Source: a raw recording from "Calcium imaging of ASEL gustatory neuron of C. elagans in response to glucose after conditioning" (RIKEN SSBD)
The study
Adult C. elegans expressing the FRET calcium indicator YC2.60 in the taste neuron ASEL were kept overnight on NaCl-free plates with 100 mM glucose (conditioned) or without (naive), then imaged in a microfluidic device while glucose at the nose was stepped. Groups are naive wild type, conditioned wild type and conditioned unc-13(e51), a synaptic transmission mutant.

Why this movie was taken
It is one of several recordings of the naive wild-type control group. Three panels show the same field of the head: CFP (left), YFP (middle), and YFP/CFP ratio (right; blue 1.5 or less to red 3.3 or more, higher meaning more calcium; brightness follows total fluorescence). Glucose starts at 15 mM, drops to 0 mM at about frame 101 (55 s) and returns to 15 mM at about frame 201 (109 s); these frames are inferred from the protocol. 241 frames, about 0.546 s apart, 0 to about 131 s; 0.4 µm per pixel. Images are aligned, background-subtracted and smoothed, without motion, bleaching or bleed-through correction. Movement and focus affect brightness; colour at dim edges or in autofluorescent tissue is not a calcium readout.

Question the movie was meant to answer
Does the ASEL calcium signal change when glucose is removed or restored in a naive wild-type worm, and if so when and in which direction?

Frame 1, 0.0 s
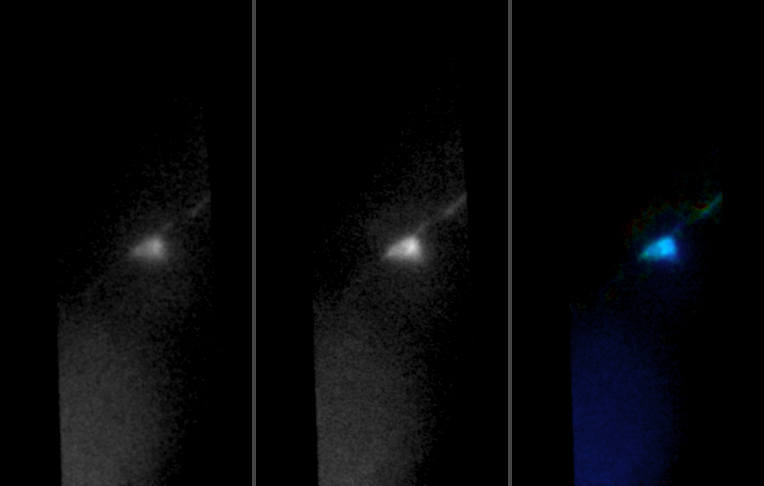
ASEL, the left member of the ASE taste neuron pair, is probably near its resting calcium level while the nose is bathed in 15 mM glucose. Its soma gives a ratio in the lower part of the scale, fairly even across the cell body apart from its dim tapering end, where the ratio is less reliable. The process leaving the soma is probably the dendrite, whose ciliated tip samples chemicals at the nose, outside this view. The axon, which would carry the signal to interneurons in the nerve ring, cannot be made out. The diffuse glow on the other side of the soma is probably autofluorescence from gut or other tissue, and reports no calcium.

In other work, a rise in NaCl excites ASEL: cGMP signalling opens TAX-2/TAX-4 channels in the cilium, the cell depolarizes, and calcium enters through voltage-gated channels. When calcium binds YC2.60, the indicator folds, CFP passes more energy to YFP, and the ratio rises.

The experiment asks whether glucose steps engage this neuron, directly or through other cells, in a worm not conditioned with glucose. A true response should move CFP and YFP in opposite directions. One frame cannot show whether this baseline is steady.

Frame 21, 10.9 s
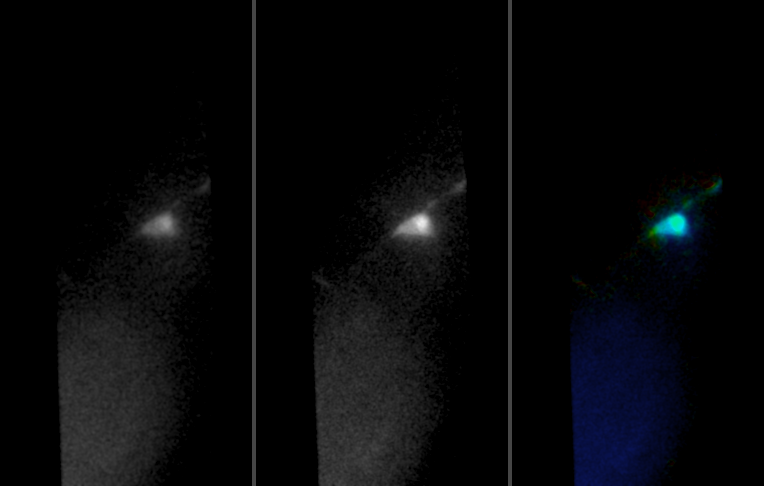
ASEL undergoes a calcium rise with no scheduled change in glucose, so this activity is probably spontaneous or driven by something other than the glucose step. Its soma holds a low ratio of about 1.8 to 1.9 until 6.0 s, supporting the earlier view of a resting level, then jumps to 2.18 at 6.6 s and 2.24 at 7.1 s, just below mid-scale. The ratio falls back only partly, to about 2.0, by 10.9 s. CFP dims by about 7% as YFP brightens by about 9% at the jump, as expected for more FRET, and the neighbouring autofluorescent tissue keeps its low ratio. The jump comes before most of the head's shift, and a similar shift at 2.2 s left the ratio low, so motion is an unlikely cause.

A brief depolarization probably opened voltage-gated calcium channels, and pumps are now clearing the calcium, with slow release from this high-affinity indicator (Kd about 40 nM, PMC4243560) perhaps prolonging the decay. Synaptic or peptide input, or the excitation light, could be the trigger. ASEL's baseline is therefore not quiet, and later responses must be judged against such events.

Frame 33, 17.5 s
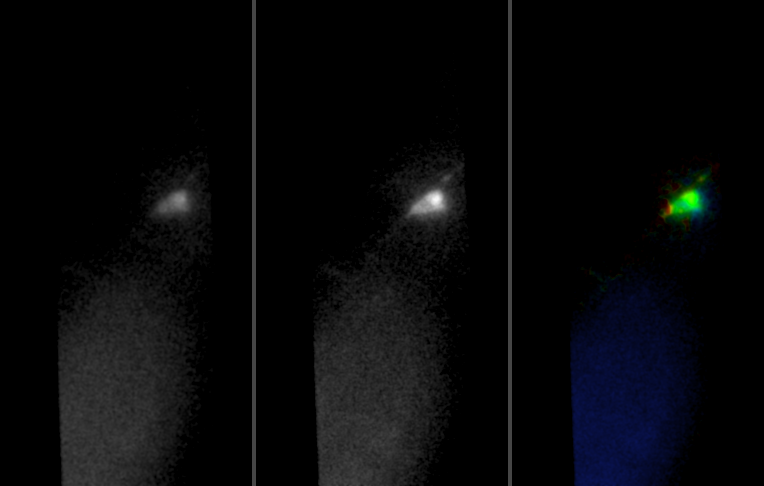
ASEL keeps re-firing calcium rises before the last one has cleared, so its calcium climbs well above the early resting level while glucose is still unchanged. The soma's ratio rises to 2.28 by 12.0 s, to 2.43 at 14.2 s and to 2.43 again at 17.5 s, with only partial falls to about 2.2 at 13.1 s and 16.4 s. CFP is dimmer in the soma at the high points while YFP brightens, and the neighbouring autofluorescent tissue keeps its low ratio, so the FRET change is real. The last rise has begun by 16.9 s, before the head's largest shift, and a shift of that size at 2.2 s left the ratio unchanged, so motion does not explain it. The very high ratio at the tapering end is probably an edge effect.

Repeated depolarizations opening calcium channels are a likely source, with each influx adding to calcium not yet pumped out. In other work ASEL gives all-or-none depolarizations that depend on the L-type calcium channel EGL-19, in an animal lacking the channels for classical sodium spikes (PMC6401061). The recovery suggested at 10.9 s was therefore only a pause. What drives the repeats remains unknown.

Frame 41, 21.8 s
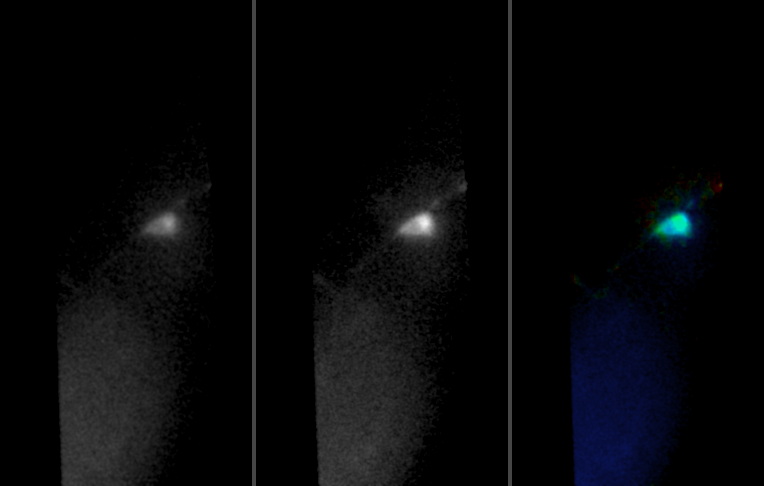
ASEL is now clearing calcium, and for about 4 s no new rise as large as the earlier ones interrupts the fall. The soma's ratio stays high at 18.0 s, drops to 2.2 by 19.1 s, slows or pauses around 19.6 to 20.2 s, then declines again to about 2.1 by 21.8 s. CFP recovers by about 12% while YFP changes little, and the neighbouring autofluorescent tissue keeps its low ratio although the head drifts, so falling FRET is the best reading. The high at 17.5 s looks like a real peak, because it persisted and then decayed over seconds, whereas the extreme ratio at the tapering end faded, as expected of an edge effect.

Channel closure has probably let plasma-membrane and ER pumps outpace influx. The widest part of the soma reads a little higher than the rest, but it already did so at the peak, so this is not evidence of slower clearance there and may only reflect less out-of-focus background over the thickest part of the cell. Recovery seems incomplete, with glucose still scheduled at 15 mM.

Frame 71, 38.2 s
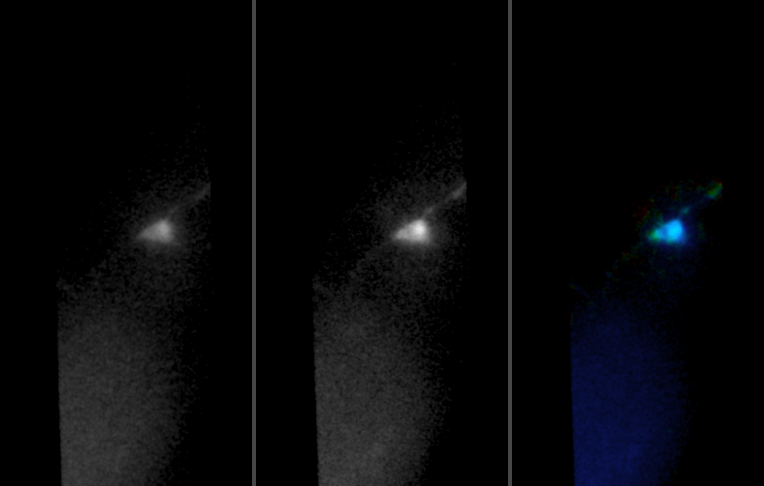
ASEL finishes most of its calcium recovery and settles near the low ratio seen at the start, while glucose is still scheduled at 15 mM. The soma's ratio falls clearly to just under 2.0 by 24.6 s and to 1.86 by 27.3 s, then stays between about 1.8 and 1.9 from 28 s to 38.2 s, so the recovery left incomplete at 21.8 s has largely run its course. Pumps have probably brought calcium down to where extrusion balances a small resting influx, with no large depolarization reopening channels: no brief rise interrupts this stretch at about two images per second.

The rounded, widest part of the soma remains marginally higher than the rest, as it was at the start and at the peak, so it says little about where calcium clears last.

YFP dims modestly and CFP does not clearly brighten as the head drifts, so focus or YFP bleaching may contribute, but a fall that levels off fits calcium clearance better than steady bleaching. ASEL's earlier firing was evidently a bout, leaving a quieter baseline before glucose removal.

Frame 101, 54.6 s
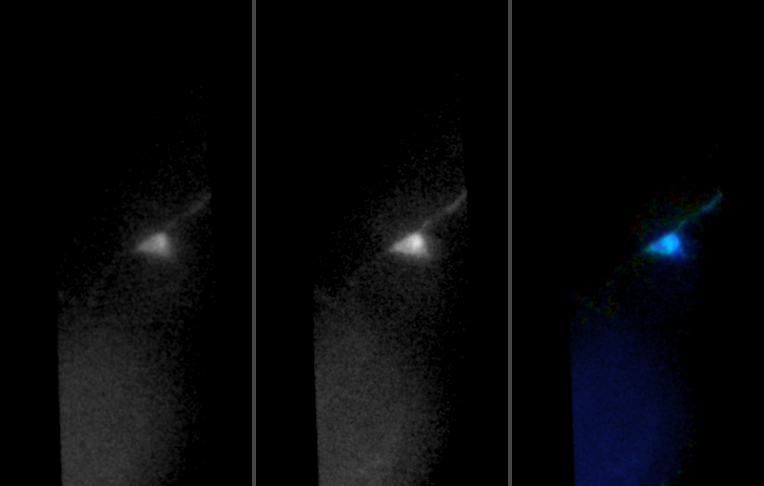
ASEL stays near its resting calcium level through the last stretch in 15 mM glucose, with no new bout of firing like the earlier one. The soma's ratio remains between about 1.7 and 1.9 in every frame from 38.2 to 54.6 s, so no brief rise is hidden in this stretch at this frame rate. It dips slightly around 43.7 s, recovers by 46.4 s and is marginally lower again at 51.9 and 54.6 s. These differences are about the size of the flicker and partly accompany head movement, so they are not clear calcium events, though a small residual decline of about 0.1, from slow clearance or YFP bleaching, is possible.

The quiet suggests that steady glucose does not by itself keep ASEL strongly active, with resting influx and extrusion probably near balance. Glucose removal is due about now, so this is the baseline for judging it. A rise should stand out, whereas a further fall would be harder to detect so close to the floor of the scale. Because ASEL also fired without a scheduled step, timing in one recording alone would be weak evidence of a glucose response.

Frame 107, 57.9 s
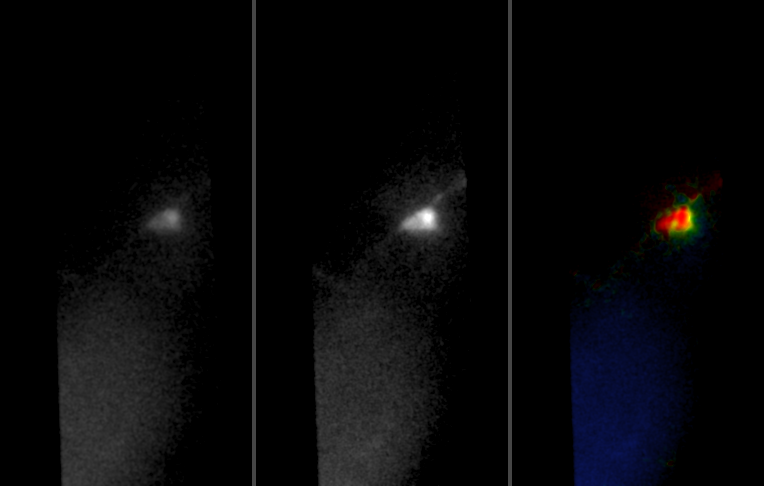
ASEL is strongly excited as glucose removal is due, and its calcium climbs from rest to near the top of the scale within about 3 s. The soma's ratio goes from 1.77 at 54.6 s to 2.27 at 55.1 s, rises further through 55.7 and 56.2 s, and is about 3.2 across much of the cell by 57.3 to 57.9 s. CFP dims by about a quarter while YFP brightens by about 30%, and the neighbouring autofluorescent tissue keeps its low ratio, so this is a genuine FRET rise. It begins before most of the head's movement.

The visible dendrite rises with the soma by 55.1 s, which fits depolarization spreading from the cilium, though the order cannot be resolved. Voltage-gated channels probably stay open or reopen faster than pumps can clear calcium, since no partial falls like those of the early bout interrupt the climb.

The timing favours a response to glucose removal, direct or through other cells. Three other naive worms and a conditioned *unc-13* worm from the same dataset also jump within about 1 s of this time, so a chance bout is very unlikely, and UNC-13-dependent synaptic release is probably not essential. An osmotic or flow change at the switch remains possible.

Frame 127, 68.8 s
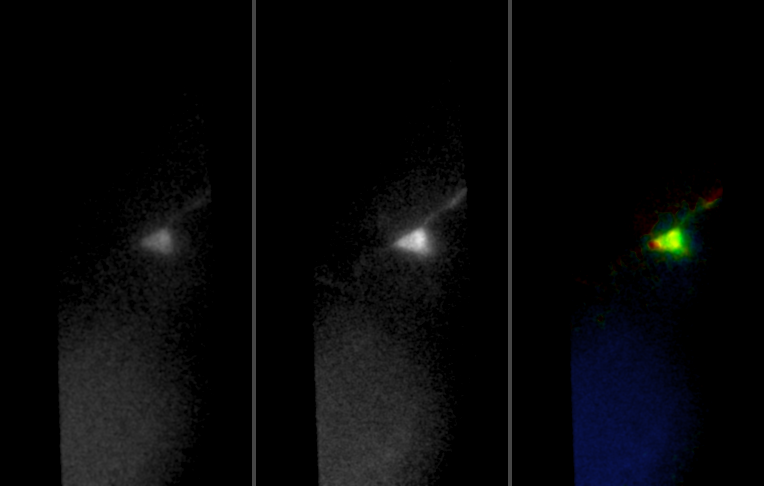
ASEL holds its calcium high for several seconds after the rise, then begins to recover while glucose is still scheduled at 0 mM. The soma's ratio stays between about 3.05 and 3.3 until 65.5 s, falls clearly from 66.1 s and is about 2.7 at 68.8 s, still in the upper-middle of the scale and far above the pre-step baseline of about 1.8. As it falls, YFP dims while CFP changes little, so some focus loss accompanies the change, but a lower ratio still means less FRET, and the autofluorescent tissue keeps its low ratio. The head shifts around 63.3 s without breaking the plateau. The display limit and likely indicator saturation (YC2.60 has a Kd of about 40 nM, PMC4243560) could hide fluctuations or an earlier fall.

During the plateau, influx probably matched or outpaced extrusion. Because no scheduled stimulus change precedes the decline, ASEL may respond to the drop in glucose more than to its absence, with adaptation in the cilium or calcium-dependent channel inactivation letting pumps catch up. The visible dendrite also seems to fall, though it is dim. The longer, higher plateau sets this response apart from the early bout.

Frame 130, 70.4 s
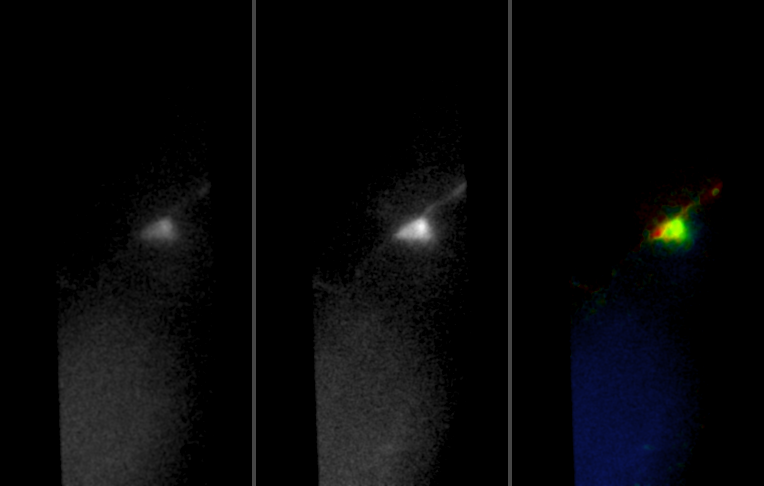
ASEL's decline slows in the upper-middle of the scale, and its calcium may be turning up again at the end, still under scheduled 0 mM glucose. The soma's ratio is about 2.7 at 69.3 s, dips to 2.6 by 69.9 s, then rebounds to 2.7 at 70.4 s, with CFP a little dimmer and YFP a little brighter. The dendrite nearest the soma also reads higher, while the autofluorescent tissue keeps its low ratio.

A renewed depolarization could be reopening calcium channels before the pumps have finished clearing, as in the early bout. However, the head shifts at 70.4 s, and the very high ratio returns at the tapering end, which is probably an edge effect, so one frame cannot establish a new rise. If the ratio stays up and then decays over seconds, as after 17.5 s, a calcium event becomes more likely. Either way, ASEL has not yet returned to rest, and recovery may not be a simple smooth decay.

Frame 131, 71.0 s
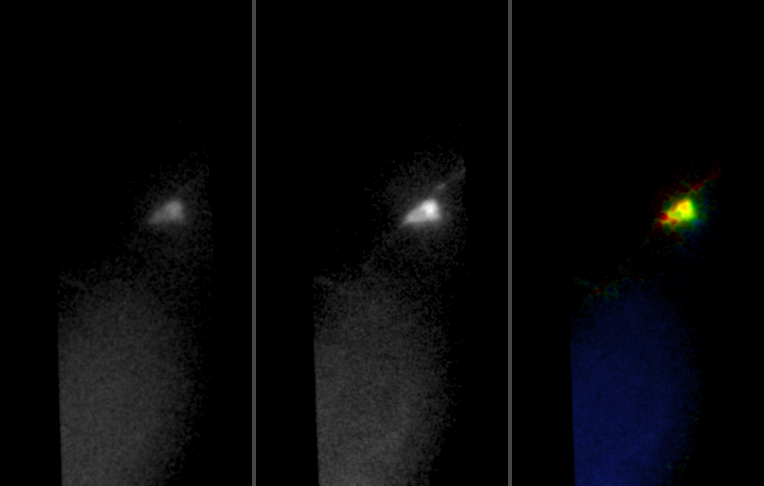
ASEL's calcium is rising again while glucose is still scheduled at 0 mM, which strengthens the upturn suspected at 70.4 s. The ratio now climbs in the widest, brightest part of the soma, to about 2.8 from the 2.6 of the dip at 69.9 s, rather than only at the unreliable tapering end. Over these two frames CFP dims by about 6% and YFP brightens by about 3%, and the autofluorescent tissue keeps its low ratio, which favours higher FRET. The head makes one of its largest moves, but CFP and YFP are recorded at the same instant, so movement cannot displace one against the other, and focus loss would dim both. The dendrite next to the soma seems to rise too, though it is noisy.

A fresh depolarization has probably reopened voltage-gated calcium channels before the pumps finished clearing the first load. With no new step scheduled, lingering drive from glucose removal, input from other neurons, perhaps linked to the head movement, or ASEL's own tendency to re-fire could each be responsible. The rise remains below the earlier plateau, and its persistence is still untested.

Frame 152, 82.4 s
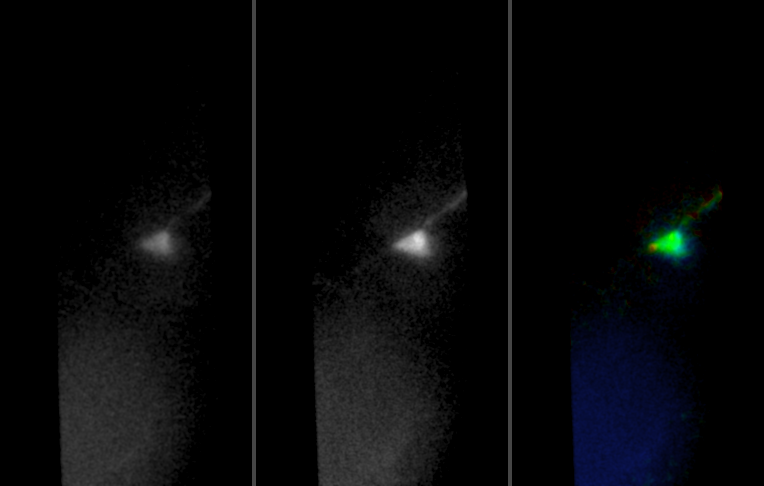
ASEL is clearing its second calcium load, at about half the rate at which it left the first plateau, with glucose still scheduled at 0 mM. The soma's ratio stays near 2.8 through 73.1 s, eases down from about 74.8 s to 2.6 at 78.6 s, and reaches 2.3, mid-scale or slightly below, by 82.4 s. This persistence followed by decay meets the test set at 70.4 s, so the upturn was a real calcium event. The autofluorescent tissue keeps its low ratio. YFP dims by the end while CFP changes little, and the head shifts at 82.4 s, so focus may contribute to the last step.

Pumps are probably working against a lingering influx that slows the fall, with no separate re-firing standing out from the flicker. Calcium remains above its pre-step level about 27 s after scheduled removal, so the response outlasts the switch but is fading without restored glucose, as adaptation would predict. The dendrite is clearer but still too patchy to compare with the soma frame by frame.

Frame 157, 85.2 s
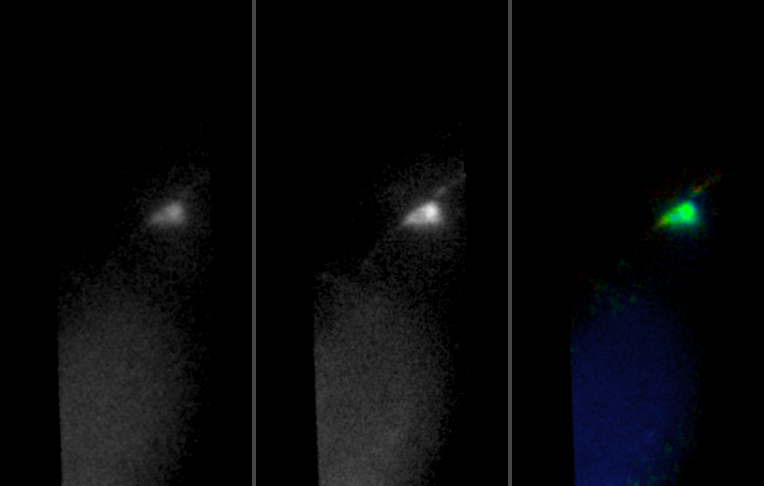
ASEL holds its calcium near mid-scale for these 3 s, so the decline that reached this level at 82.4 s has stalled or become too slow to resolve. The soma's ratio dips slightly at 83.0 and 84.6 s and recovers by the following frame each time. These changes are no larger than the flicker, and the head is moving, most clearly by 85.2 s, so they are not evidence of separate firings. The autofluorescent tissue keeps its low ratio.

About 30 s after scheduled glucose removal, ASEL still reads above its pre-step level. A modest influx, perhaps through voltage-gated channels in a cell that remains slightly depolarized, is probably nearly balancing extrusion. Slow calcium release from the indicator could also flatten the tail, although it would not hold the ratio up indefinitely. This pause fits lingering drive at 0 mM glucose, but is too short to show that adaptation has stopped or to rule out ongoing spontaneous activity. The dendrite remains too dim and patchy to show where any influx arises.

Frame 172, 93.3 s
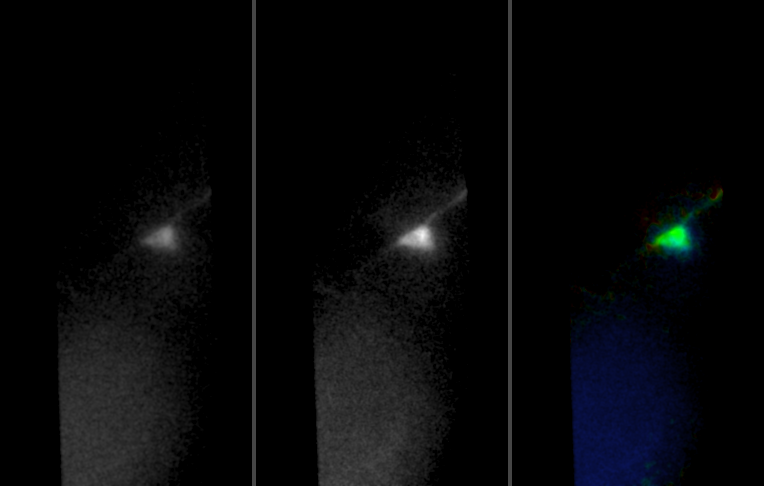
ASEL undergoes another calcium rise on top of its elevated level, then clears it, all under scheduled 0 mM glucose. The soma's ratio edges up at 86.2 s, reaches 2.7, in the upper-middle of the scale, by 87.9 s, then falls through 89.5 and 90.6 s to 2.3, near mid-scale, by 93.3 s. CFP is dimmer at 87.9 s while YFP is brighter, and the autofluorescent tissue keeps its low ratio, which shows higher FRET. The head shifts only slightly as the rise appears, and the decay over about 5 s is hard to explain by motion. The stall at 85.2 s was therefore a pause before re-firing.

A depolarization probably reopened calcium channels briefly, and pumps then removed roughly what entered. Calcium peaks lower than in the second rise and well below the first plateau because it starts from a lower level, but it climbs by about 0.4, slightly more than the 0.3 of the second. ASEL's re-firing is therefore not clearly weakening, even though the level beneath it has fallen. Lingering drive from glucose removal and spontaneous re-firing remain alternatives. The dendrite is clearer now, and its stretch beside the soma reads near mid-scale at 93.3 s, so the elevation is probably not confined to the soma.

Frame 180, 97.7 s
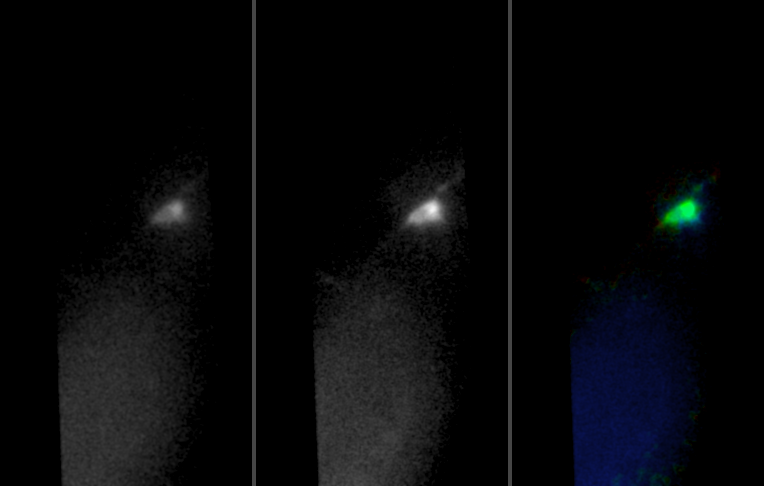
ASEL's calcium stays close to mid-scale for these 4 s, with no clear new firing, so the last rise has been cleared only down to the same raised level as before it. The soma's ratio dips slightly at 93.9 s, is a little higher at 95.0 s, then eases to just below mid-scale by 97.2 to 97.7 s. These steps are about the size of the flicker and accompany head movement, so at most they suggest a slow decline. The high ratio at the tapering end at 93.9 s is probably a movement or edge effect, while the autofluorescent tissue keeps its low ratio.

More than 40 s after scheduled glucose removal, calcium still reads above its pre-step level. Repeated return to this level makes slow indicator release a less likely sole cause, and favours a small continuing influx that nearly balances the pumps. Whether absent glucose or ASEL's own excitability sustains it cannot be separated here. If this level holds until glucose returns, a fall should be easier to detect than from rest.

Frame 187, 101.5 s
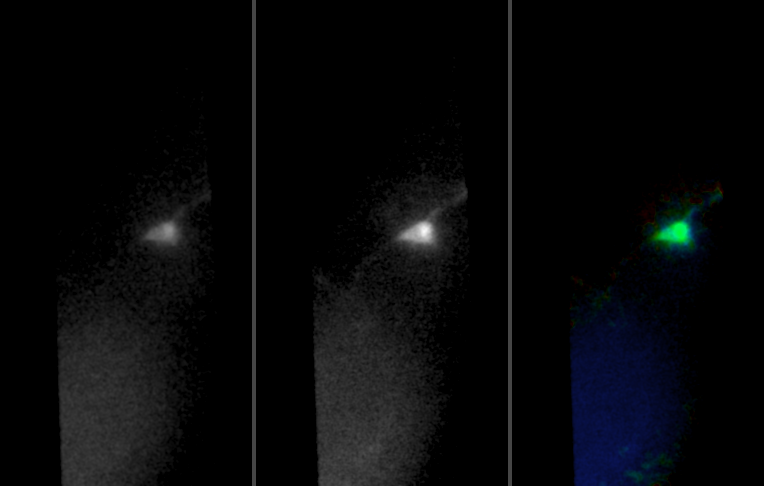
ASEL's calcium stays just below mid-scale with no new firing and no net drift over these 4 s under scheduled 0 mM glucose. The soma's ratio reads about 2.3 from 98.3 to 99.9 s and 2.25 at 101.5 s, the level it had at 97.7 s. During the slightly higher readings CFP and YFP brighten together, which points to better focus rather than more FRET. The high ratios at the tapering end at 98.8 and 101.0 s each vanish by the next moment, as expected of an edge effect, and the autofluorescent tissue keeps its low ratio.

About 8 s without an obvious re-firing suggests that drive on the cell is weakening or pausing, while a small influx still nearly balances the pumps. The dendrite is more visible at 101.5 s and reads lower than the soma beside it, but it is so dim that background could pull its ratio down, so a real calcium difference is not established. Glucose is due back in about 8 s, so a fall at that time must stand clear of this nearly flat level to count as a response.

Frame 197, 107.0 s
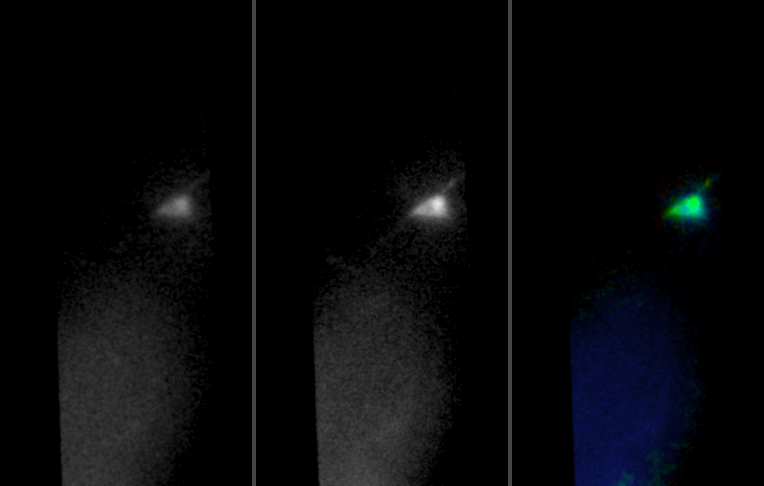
ASEL's calcium slips slightly lower under scheduled 0 mM glucose and then wavers, with no clear new firing. The soma's ratio falls from 2.25 to about 2.1 by 102.6 s, then moves between 2.1 and 2.2, reading lowest at 102.6 s and 105.9 s and partly recovering between them and at 107.0 s. These swings are about the size of the flicker, and the head shifts repeatedly, most at 104.8 and 106.4 s, so the last upturn is not evidence of re-firing. The autofluorescent tissue keeps its low ratio.

Extrusion is probably slightly ahead of a small remaining influx, as expected if drive from glucose removal is fading, though YFP bleaching could add to so slow a drift. The higher ratio at the tapering end and lower ratio on the opposite margin look like a small offset between channels rather than a calcium gradient. ASEL still reads well above its pre-step level of about 1.8 some 2 s before glucose is due back, so the test is whether its calcium breaks from this wavering decline.

